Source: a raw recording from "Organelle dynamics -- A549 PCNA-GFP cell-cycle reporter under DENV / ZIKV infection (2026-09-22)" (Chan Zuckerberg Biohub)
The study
A549 human lung adenocarcinoma cells, endogenously tagged with PCNA-GFP, were left uninfected or infected with Dengue or Zika virus at MOI 5 (70,000 cells seeded per well) and imaged live in 3D on the mantis label-free and light-sheet microscope.

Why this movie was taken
It is one of 28 uninfected control fields from well C2, a comparison for the Dengue (C3) and Zika (C4) wells. Nobody chose it for what it shows. Left: PCNA-GFP in white, a cell-cycle reporter that marks DNA replication foci in S phase. Right: label-free phase of the same field, one plane. There are 91 frames, 30 min apart, from 3 to 48 h after the other wells were infected; 0.227 µm per pixel. Fluorescence is a projection that may not span the cells' whole depth, reduced in size and shown at gamma 0.55 with fixed contrast; the brightest parts can saturate. Bleaching, drift and focus are uncorrected. No channel reports infection, and the archive's virtual-stain channels are not shown. Fields of one well can overlap, so they are not independent replicates.

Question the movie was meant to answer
How do the PCNA signal, the cell cycle and the appearance of uninfected cells behave over this period, as a baseline for infected wells?

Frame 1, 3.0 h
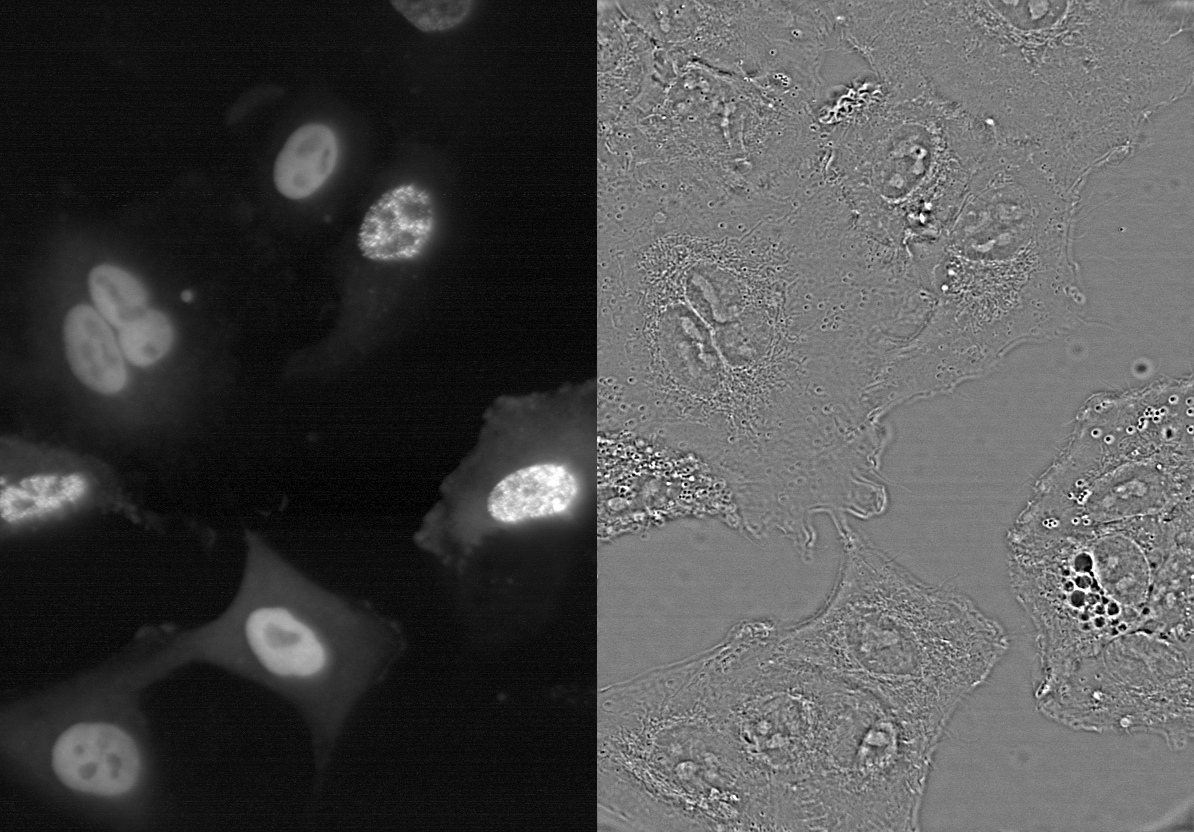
PCNA is a ring-shaped clamp that encircles DNA and holds polymerases and repair factors at the replication fork. In G1 and G2 most of it is free in the nucleoplasm. In S phase it gathers at active forks, so the foci pattern reports replication and its approximate stage. A549 cells normally cycle about once a day, so 45 h should allow S-phase entry, exit and mitosis to be followed as a baseline for Dengue and Zika wells.

The uninfected population is unsynchronised. Four nuclei, two of them cut by the field edge, carry PCNA foci and are replicating DNA; their dense, nucleus-wide speckle suggests early to mid S. The others hold smooth PCNA excluded from nucleoli, fitting G1 or G2, which one frame cannot separate. A cluster of three smooth nuclear bodies within what looks like one broad cytoplasm suggests a multinucleate cell, perhaps from failed cytokinesis. Two of the bodies meet at a neck that a nucleolus seems to span, so they may be lobes of one nucleus; overlapping cells remain possible.

Several nuclei clear in phase, including two in the lower group and one beside large vacuole- or lipid-droplet-like bodies, show little or no PCNA-GFP. These cells probably lack the tag or express little, so absent signal cannot be read as a cell-cycle state. The cells are flat and spread, with open substrate between the groups and no rounded mitotic cell.

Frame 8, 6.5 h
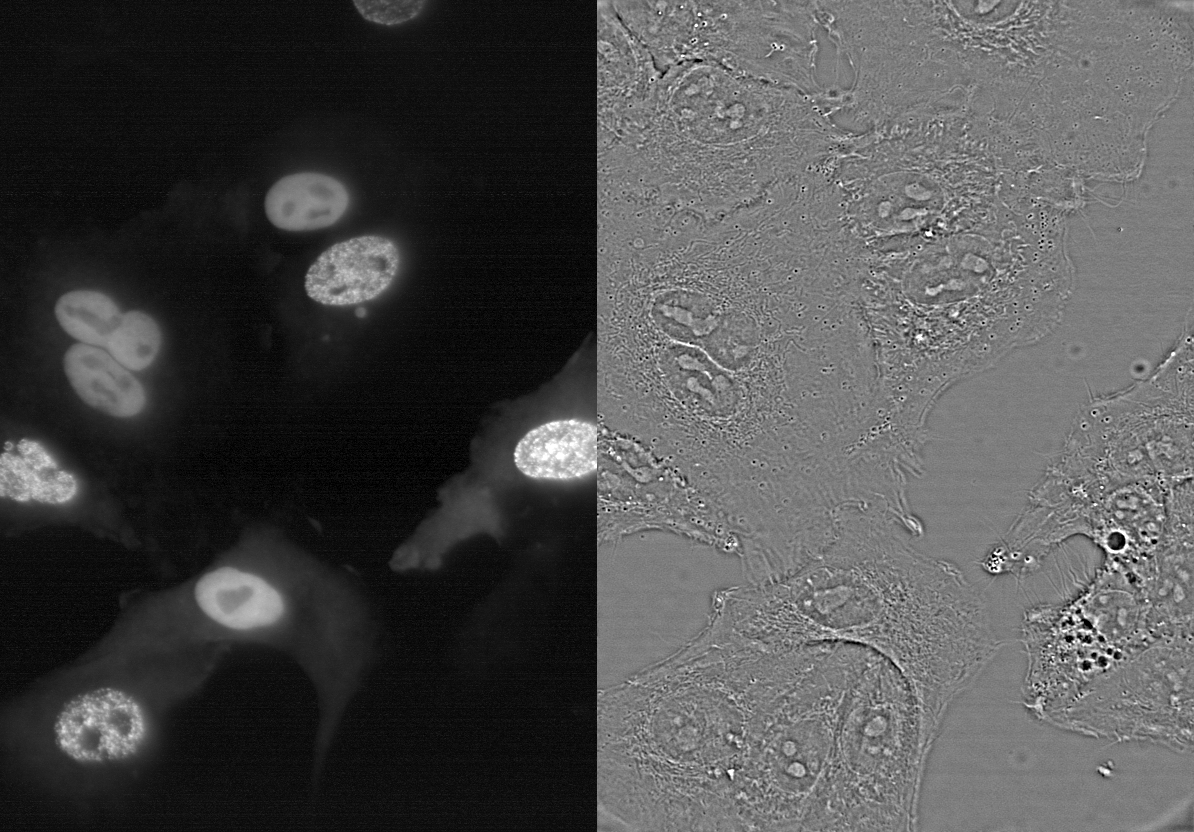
The lower-left cell starts replicating its genome: its PCNA stays smooth through 5.0 h, then gathers into foci at 5.5 h that brighten and sharpen by 6.5 h. This places it in G1 beforehand, which a single frame could not show. Free PCNA is probably being loaded by RFC onto DNA as CDK activity fires origins.

The droplet-bearing cell at the right gives the field its first division. Its nucleus turns granular at 4.0 h, the cell is round on retraction fibres at 4.5 h, two daughters are parting by 5.0 h, and both have nuclei with nucleoli by 5.5-6.0 h, having shared out the droplets. Its PCNA-GFP barely exceeds background, so the mitosis is plain only in phase. The gap that opens beside the right-hand tagged cell is space this neighbour vacated; meanwhile the tagged cell's broad sheet narrows to a process.

The four nuclei already in S remain there, as expected if S phase lasts many hours. In the upper one, coarse clumps give way to finer, denser foci. The newly entered nucleus now resembles its earlier pattern, so this is probably progress through S, although a focus change could contribute. The clustered nuclei move together and stay smooth, supporting the multinucleate reading.

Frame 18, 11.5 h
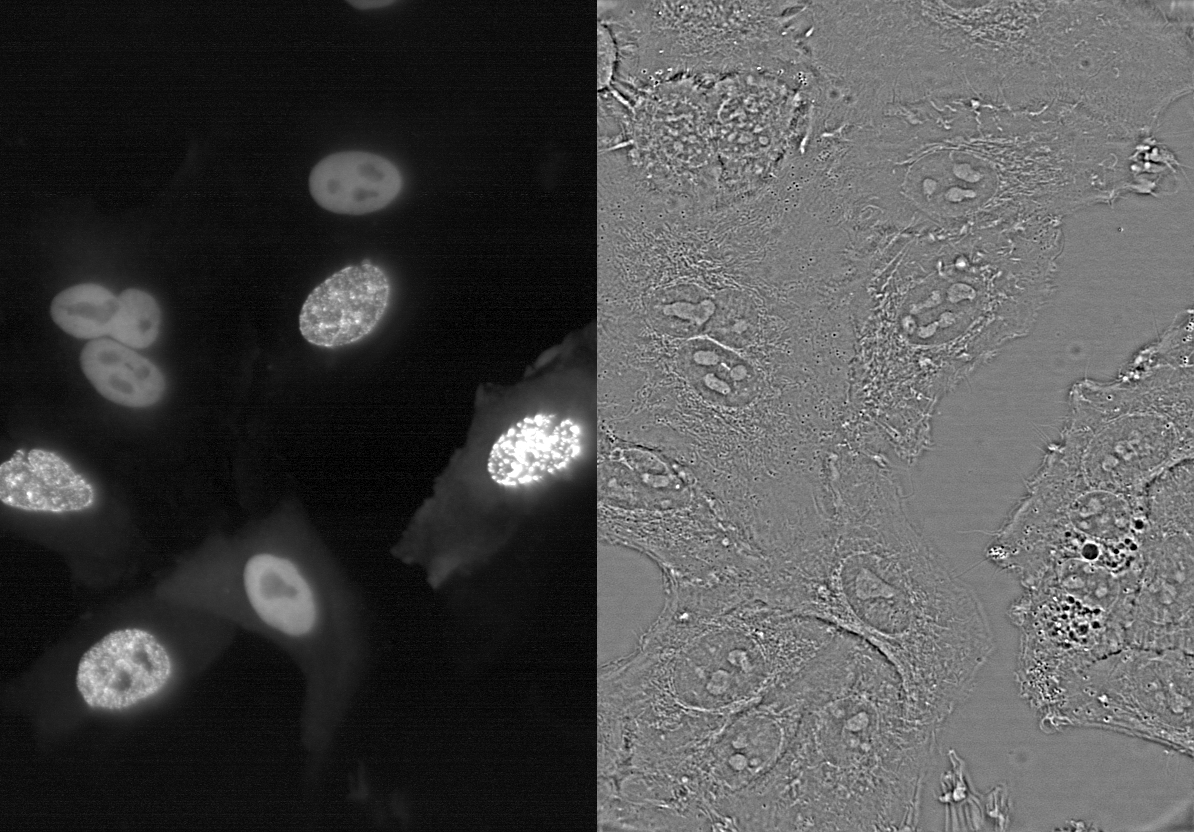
The uninfected population keeps dividing. The upper-left cell, which lacks detectable PCNA-GFP, is flat at 10.0 h; at 10.5 h its chromosomes have condensed and it is rounding on retraction fibres. Two round daughters stand side by side by 11.0 h, and by 11.5 h they are flattening around re-formed nuclei. Rounding gives the spindle room, while the fibres keep the cell anchored. A neighbour at the upper-left edge is itself round on fibres at 11.0-11.5 h. Phase alone records these mitoses, so counting divisions by PCNA would miss them.

Replication advances in the tagged cells. The right-hand nucleus gathers PCNA into fewer, larger, very bright clumps, as in late S when clustered heterochromatin is copied, although saturation hides detail within them. The lower-left nucleus enlarges and packs in finer, denser foci, consistent with S-phase progress. The top-edge nucleus looks smooth at 11.5 h and may have entered G2, but only a sliver is visible. The clustered nuclei and the lower central nucleus remain smooth.

The right-hand cell's process is probably a leading edge: it broadens and its nucleus follows, while the adjacent gap closes as the daughters of the droplet-bearing cell respread.

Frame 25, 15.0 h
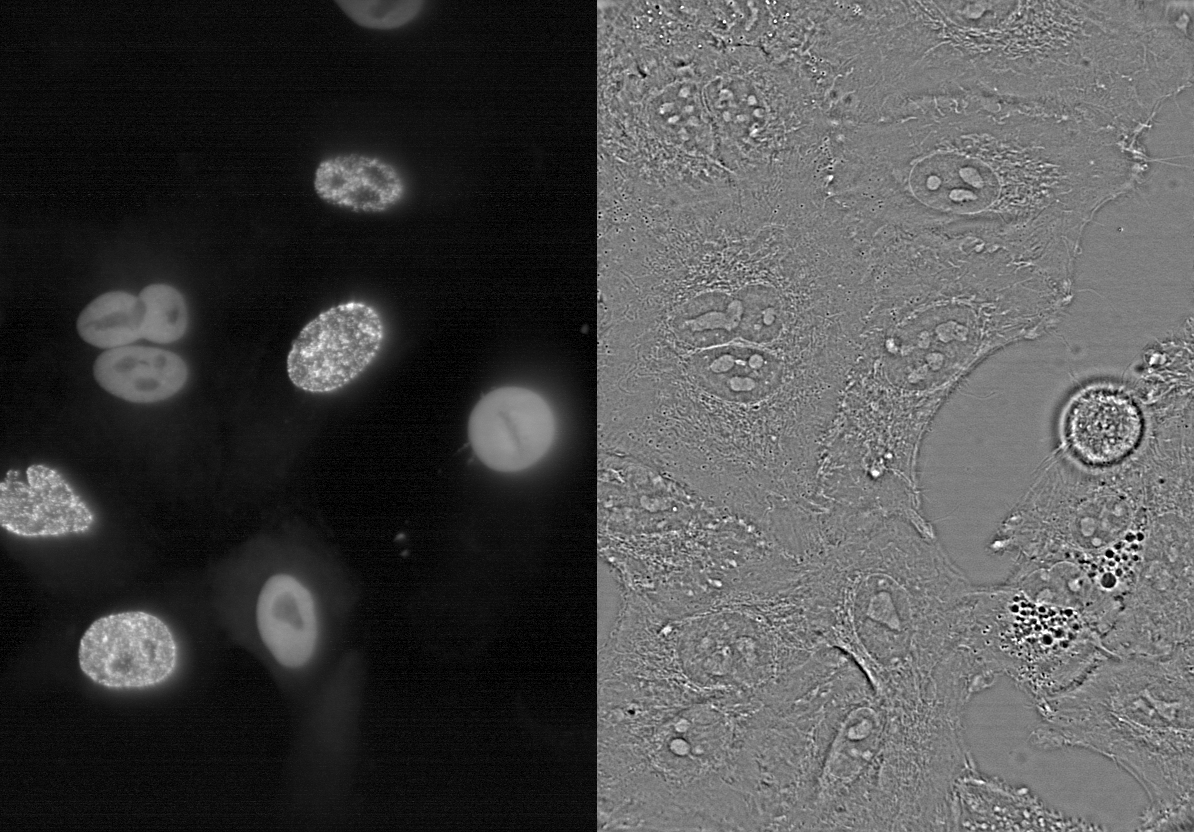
The right-hand cell completes replication and enters mitosis. Its late-S clumps persist at 12.0 h, only a few foci remain at 12.5 h, and PCNA is smooth by 13.0 h as clamps are unloaded from finished DNA. The nucleus is still intact at 14.0 h, which makes G2 short, about 1-2 h. By 14.5 h the nuclear envelope has broken down: PCNA fills the whole cell and dims by dilution rather than evident loss. The cell retracts its process, leaving thin fibres, and is round by 15.0 h. The dark bar across it is probably the metaphase plate seen edge-on, since condensed chromosomes exclude PCNA.

The uppermost complete nucleus enters S, with foci emerging around 14.0 h and distinct by 14.5 h, so it was in G1. The upper-central nucleus, replicating since 3 h, still carries foci, giving an S phase of at least 12 h.

The earlier untagged division at upper left now shows two paired nuclei with re-formed nucleoli; whether their cytoplasms have separated is unclear. A cell beside them pulls back onto long retraction fibres at 12.0 h, blebs at 12.5 h and is flat by 13.0 h, so it probably divided too. The clustered nuclei remain smooth and in step.

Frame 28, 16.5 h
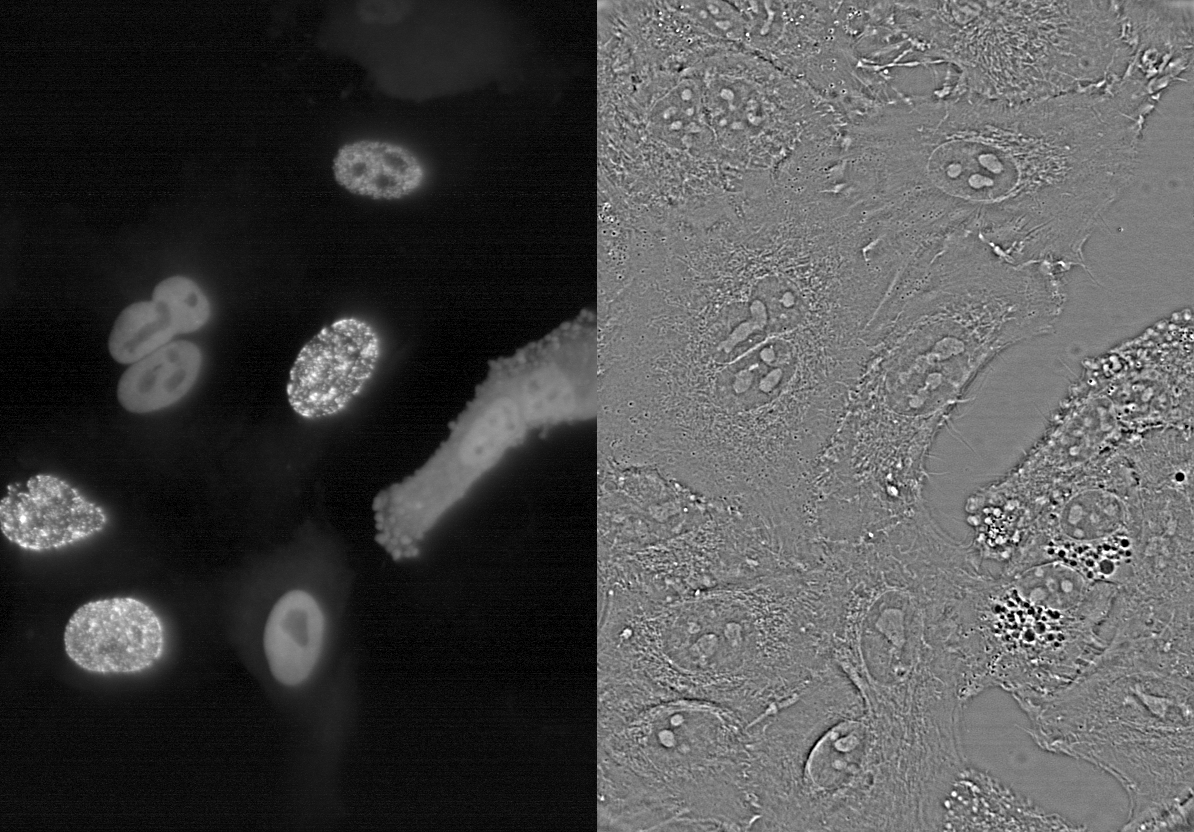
The right-hand cell segregates its chromosomes and returns to interphase. By 15.5 h a narrow waist separates two lobes along an axis perpendicular to the 15.0 h dark bar, supporting its reading as a metaphase plate. Blebs cover the lobes, probably as actomyosin contraction forces cytoplasm out where the cortex is weak. The pair flattens by 16.0 h, and two nuclei become brighter than the cytoplasm by 16.5 h: rebuilt envelopes are probably re-importing PCNA. They lack foci, as expected in early G1. The nuclei lie close and the waist is no longer visible, so complete abscission cannot be confirmed.

The top-edge cell also enters mitosis, supporting its earlier G2 reading: it rounds on retraction fibres by 15.5 h, PCNA spreads through its cytoplasm, and it is flattening by 16.5 h. Its division is out of view.

The upper-central nucleus gathers PCNA into coarser foci, including at its rim, suggesting mid-to-late S after at least 13.5 h. The three clustered nuclei rotate together, still smooth.

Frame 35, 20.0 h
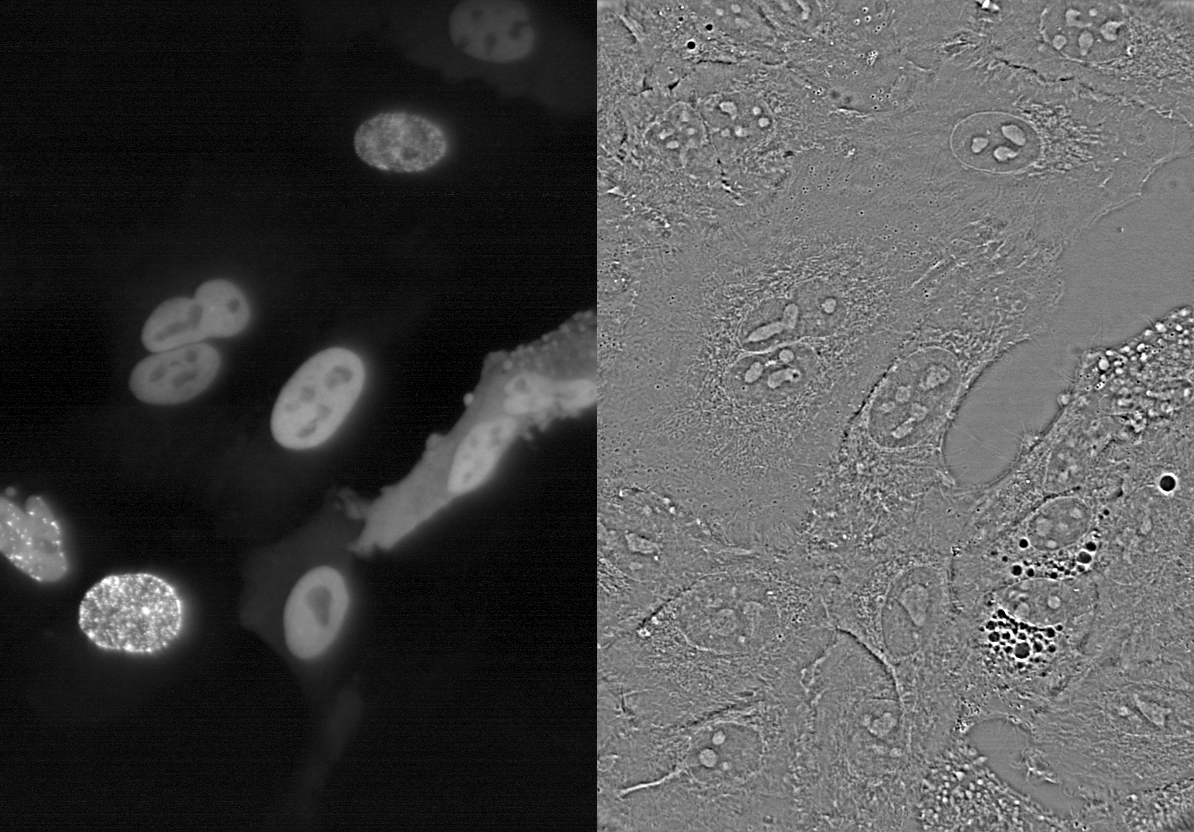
The upper-central and left-edge cells finish copying their genomes about an hour apart. In the upper-central nucleus, PCNA condenses into large, separate late-S clusters by 18.0 h, leaving dark nucleoplasm between them. Only pinpoint foci remain at 19.0 h and the nucleus is smooth by 19.5 h, so it is now in G2. The nucleoplasm brightens as the foci vanish, so PCNA is released rather than lost; in other cells, ATAD5-RFC unloads clamps from finished DNA. Its S phase lasted at least about 15.5 h, long for a roughly daily cycle, and light stress or the tag may contribute. The left-edge nucleus still has many late-S clusters at 19.5 h, but few by 20.0 h.

The lower-left nucleus, 14.5 h after S entry, shifts from fine to coarser foci, probably mid-S. The uppermost complete nucleus still carries fine speckle.

The right-hand daughters bleb less and show nucleoli in brighter nuclei, while cytoplasmic PCNA persists. At the top edge, one smooth post-mitotic nucleus re-forms, fitting early G1. The clustered nuclei stay smooth.

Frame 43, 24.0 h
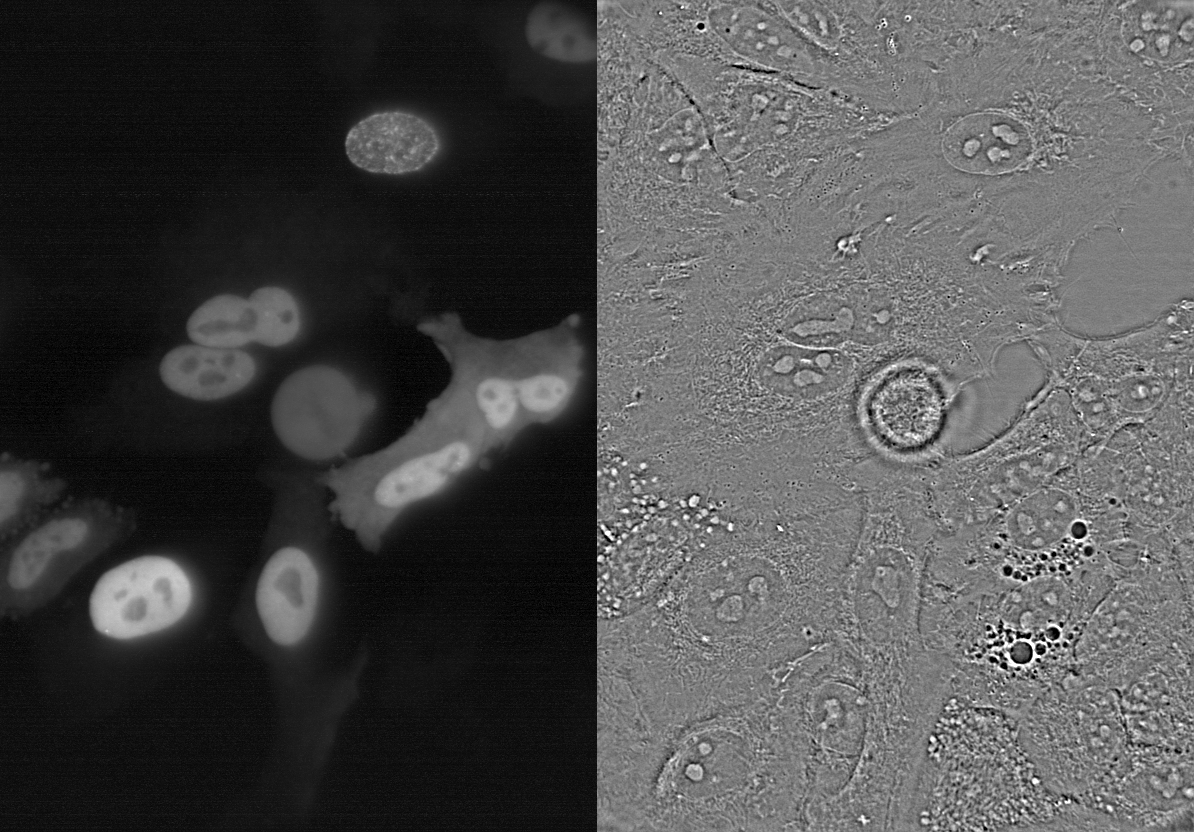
The upper-central cell enters mitosis but does not leave it. After about 2 h of G2, PCNA fills the whole cell by 21.5 h around a dark bar, probably the metaphase plate. The bar turns yet remains unsplit at 24.0 h, at least 2.5 h later, whereas the right-hand cell passed from envelope breakdown to segregation within about 1 h. An unsatisfied spindle checkpoint is a likely cause, perhaps promoted by replication or light stress. The left-edge cell, whose G2 nucleus is deeply notched with a small PCNA-containing body beside it, is round at 22.5 h, about 2-2.5 h after its last foci. It has split in two by 23.0 h, and each daughter has a nucleus by 23.5-24.0 h.

The lower-left nucleus finishes S: PCNA gathers into large late-S clusters at 22-23 h, then is released, leaving smooth nucleoplasm by 24.0 h, about 18 h after entry. The uppermost nucleus still replicates.

Two untagged cells at lower right probably divide around 22 h, again visible only in phase. Correcting my two-nuclei account, the right-hand division now shows three nuclear bodies, two of them touching, in apparently continuous cytoplasm; missegregation or a lobed nucleus is possible.

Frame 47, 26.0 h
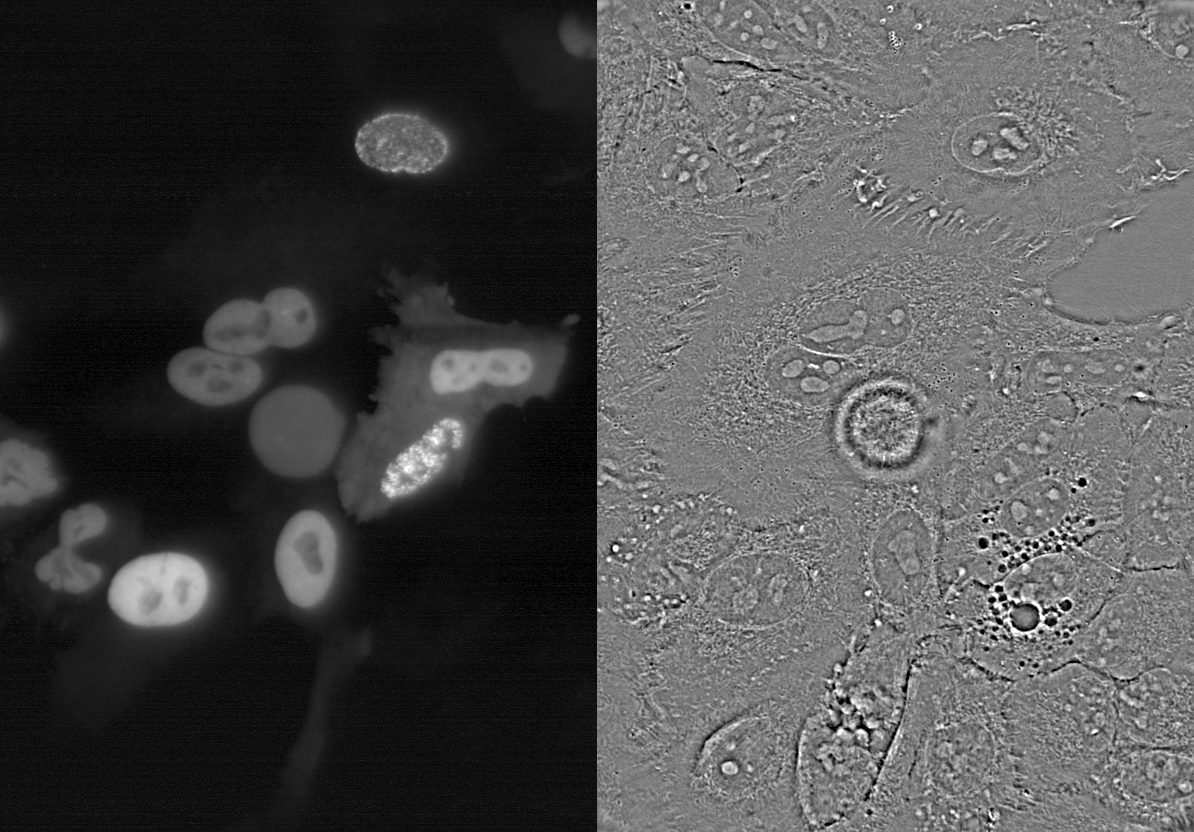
One right-hand daughter nucleus starts its next S phase about 9 h after chromosome segregation. Its PCNA, smooth or nearly so at 24.0 h, is on coarse, bright foci by 24.5 h that become denser through 26.0 h, so clamps probably load rapidly at origins. The lower-left and uppermost nuclei also began S with coarse foci, so the pattern is not special to this cell, although damage-associated loading cannot be excluded. Its sister bodies stay smooth. Nuclei sharing cytoplasm usually enter S together, so this asynchrony favours separate, overlapping daughters. The smooth pair now forms one dumbbell, supporting a lobed nucleus.

The upper-central cell remains round with diffuse PCNA, at least 4.5 h after entering mitosis. Its dark bar is no longer distinct, through plate rotation or disorganisation.

The left-edge daughters' nuclei become lobed, and one constricts into two linked lobes by 26.0 h. Their mother's nucleus was already notched before mitosis, so an inherited lamina or chromosome defect may be as likely as missegregation. The lower-left nucleus remains in G2, about 2 h after S. The uppermost nucleus, 12 h into S, gains rim foci, suggesting mid S.

An untagged cell at the bottom divides: its chromosomes have condensed by 25.5 h, and at 26.0 h a blebbing furrow separates two daughters.

